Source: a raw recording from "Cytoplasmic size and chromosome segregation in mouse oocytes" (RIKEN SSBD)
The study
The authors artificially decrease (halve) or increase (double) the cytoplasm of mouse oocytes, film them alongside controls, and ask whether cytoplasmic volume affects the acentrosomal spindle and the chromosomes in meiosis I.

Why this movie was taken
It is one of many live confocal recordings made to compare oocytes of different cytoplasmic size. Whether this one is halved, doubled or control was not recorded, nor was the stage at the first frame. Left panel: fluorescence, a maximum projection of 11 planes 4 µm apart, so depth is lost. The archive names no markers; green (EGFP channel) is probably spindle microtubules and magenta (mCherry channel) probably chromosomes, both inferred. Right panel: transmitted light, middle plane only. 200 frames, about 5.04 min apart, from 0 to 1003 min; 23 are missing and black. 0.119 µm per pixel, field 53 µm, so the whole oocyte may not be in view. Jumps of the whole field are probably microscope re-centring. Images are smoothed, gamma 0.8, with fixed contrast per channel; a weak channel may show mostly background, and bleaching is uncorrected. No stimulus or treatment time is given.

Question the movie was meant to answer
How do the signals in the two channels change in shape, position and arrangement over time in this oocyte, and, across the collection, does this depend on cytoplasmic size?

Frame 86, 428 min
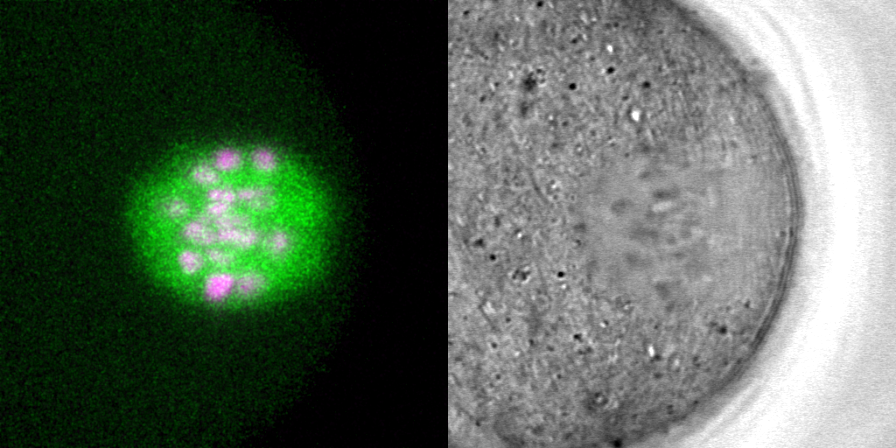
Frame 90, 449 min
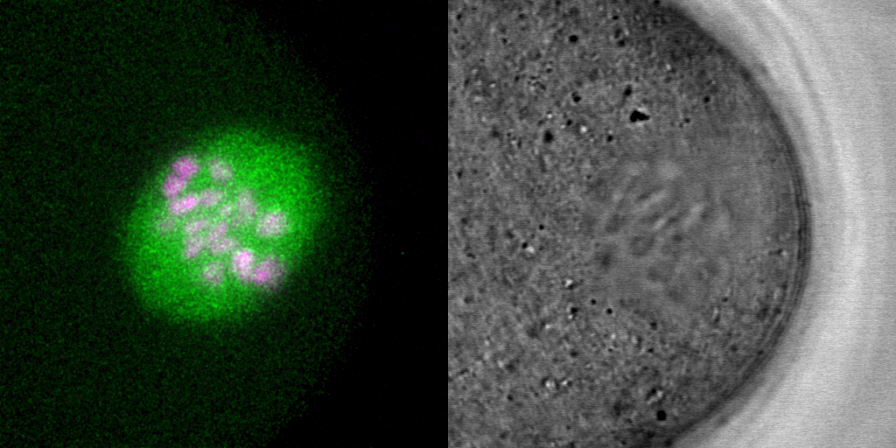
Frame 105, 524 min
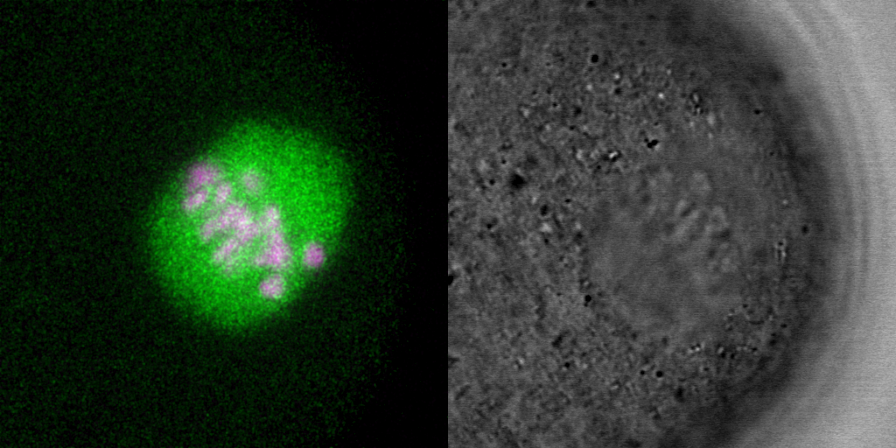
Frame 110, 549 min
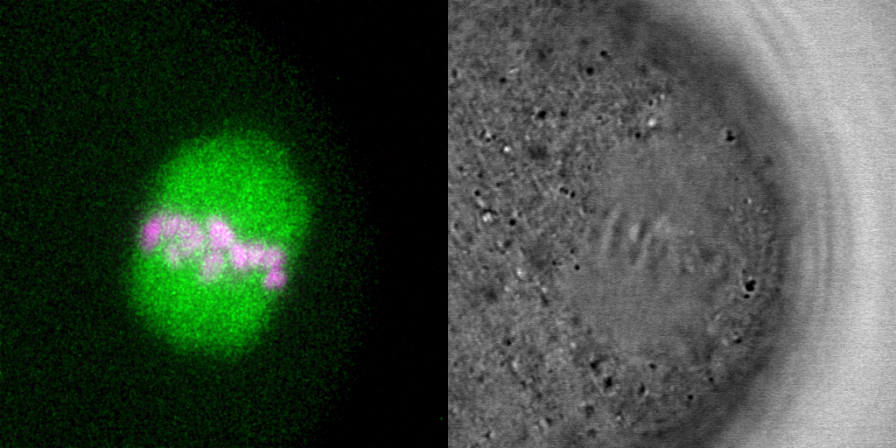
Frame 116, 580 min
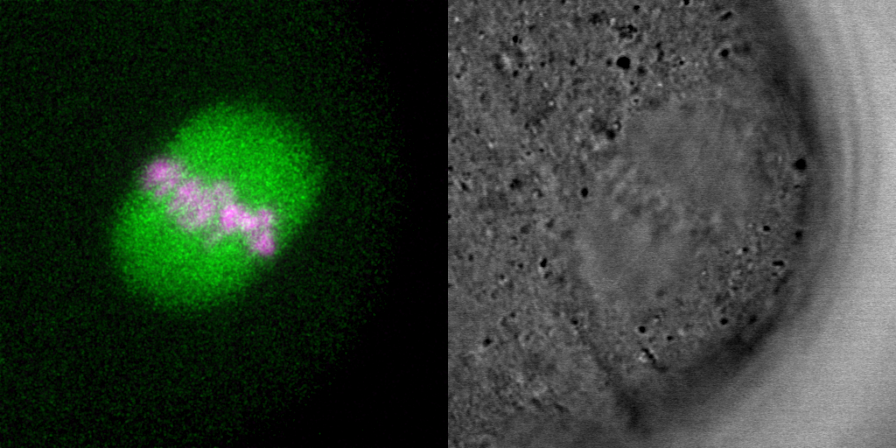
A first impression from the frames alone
The spindle rocks slowly between a cortex-directed axis and a cortex-parallel axis, through the same sector each time. Seen: the axis points most directly at the cortex at about 428 min, is nearly parallel to it at 549 min, points back at 685-746 min, and is nearly parallel again from 907 min to the end. In the sampled frames after 428 min the belt slants the same way at all intermediate positions, so the swing reverses along its own path rather than going full circle. The notes describe single turns but not this two-cycle pattern. Inference: reversible rocking suggests a weak tether or two competing states (pole pulled to the cortex versus spindle lying flat) rather than free drift. Only about two swings are seen, so chance wandering within 90 degrees is not excluded.

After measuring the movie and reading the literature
Egg spindle swings towards and along cell edge
In one mouse egg cell that had not divided about 16 hours after its nuclei broke down, the chromosome-separating spindle turned from pointing roughly at the nearby cell edge to lying nearly along it, back again, and along it once more; one cell cannot show whether something tethers it or it wanders.

The decisive tests could not be run: the third dimension is lost, no actin marker or inhibitor is available, and the pattern rests on one oocyte (three legs; 0 of 3 other movies repeat it clearly). What is seen is the turning; why it turns is untested.

This oocyte starts with two germinal vesicles in one cytoplasm, so it is very probably fused. Both break down, and the microscope then follows one chromosome set. It forms a bipolar spindle beside the cortex and is still in metaphase at 1003 min.

The turning is real in projection. Measured by spindle outline and, separately, by chromosome belt, the axis lies about 10-17 degrees from the cortex normal at frames 84-88, 57-66 at 107-118, 12-17 at 134-142, near 13-18 at 155-161, and 66-74 at the end. Noise is about 3 degrees; overlays agree by eye.

Could projection make this? Not alone: a spindle circling at fixed tilt would look 19-21 um long when seeming to point at the cortex, but it measures 24-25 um. It is nevertheless shorter there, allowing 26-44 degrees of tilt, so the true swing may be smaller. An in-plane roll of the cell is unlikely, because the cortex normal turns only 0.17 degree per degree; out-of-plane roll is open, and granule tracking failed.

A tether or two competing states cannot be separated from wandering. For wandering: angular spread grows roughly linearly for about 150 minutes, and 28-62% of matched random walks cover as small a range. The 'same sector' also depends on the first frame chosen: from frame 52 the green axis crosses the normal, covering 109 degrees, though the belt shows less of this. Against wandering: three large swings in so small a range occur together in only 0.5-3% of simulations, and spread falls at long lags. That criterion was set after seeing the track. I favour weakly constrained turning (about 55%) over a tether (about 22%).

In the other movies, L10's MI spindle stays near-parallel to the cortex; L2's turns out and back before anaphase, and its MII spindle turns one way by about 195 degrees; L23's turns back and forth, but its cortex reference is unreliable.

The source paper could not be opened; its abstract does not mention orientation. The nearest paper opened says mouse MI spindles do not rotate or oscillate in metaphase (PMC8077531). What remains new is a single apparent exception in an unusual, undivided oocyte.

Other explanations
A. Weak tether or two competing orientation states, about 22%. For: joint random-walk chance 0.5-3%; dwell near 15-20 deg (frames 134-161) and near 70 (190-200). Against: range ordinary for a random walk; also a dwell at 45-50 deg (frames 94-106); sector crossed earlier; three legs in one cell.
B. Whole-oocyte roll, about 7%. The spindle sits about 16 um from the fitted cell centre, so an in-plane rigid roll would turn the cortex normal equally; it turns 0.17 deg per deg (r 0.48), so a small part could be roll. Granule tracking could not decide (inliers 0.11; synthetic 4 and 8 deg rotations recovered). Out-of-plane roll not excluded.
C. Projection of a spindle circling the cortex normal at fixed tilt, about 6% as sole cause. Predicted length 19-21 um and ratio 1.07-1.13; measured 24.1-24.7 um and 1.26-1.33. Tilt as a partial contributor remains likely.
D. Influence of a second spindle in shared cytoplasm, about 10%. Two germinal vesicles lie in one cytoplasm in frames 1-10; only one chromosome set is followed from frame 13. Fate of the other not seen; untestable here.

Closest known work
Nearest: PMC8077531 (opened). It states that the mouse MI spindle 'does not undergo oscillatory movements or rotation during metaphase' and migrates straight along its long axis. Same organism and stage. Left as new: a large reversible change of projected axis in one undivided oocyte that began with two germinal vesicles. This is an unusual cell, so it does not overturn that general statement.
PMC8448345 (opened): MII spindle kept parallel to the cortex, then rotates one way after activation by opposing RhoA/Cdc42 forces; about 29% of PLK1-inhibited spindles spin around the periphery. Differs in stage, trigger and reversibility.
PMC7341875 (opened): analysed only spindles that stayed horizontal and in one orientation through anaphase, so others may turn; not measured.
PMC6063951 (opened): bivalents, not the spindle, rotate.
PMC7125192 (opened): no match for rotation.
PMC7253481 (opened): same laboratory, EGFP-Map4 and H2B-mCherry, electrofusion; no rocking in passages read.
PMC6959240, PMC7054987 (abstracts only): actin-driven spindle migration and active diffusion, possible drivers.

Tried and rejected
Tests the claim needs that cannot be run: 3D pole tracking (only projections supplied); actin or myosin labelling and inhibition; a large sample. Granule block-matching failed on real 5-min gaps. Fitted-circle normals in L2 MII and L23 are unreliable and were not used for cortex angles. Fixed-tilt precession was tested and rejected as sole cause. Cell radius was not used: short-arc fits vary. The first analysis run gave no output and was rewritten.

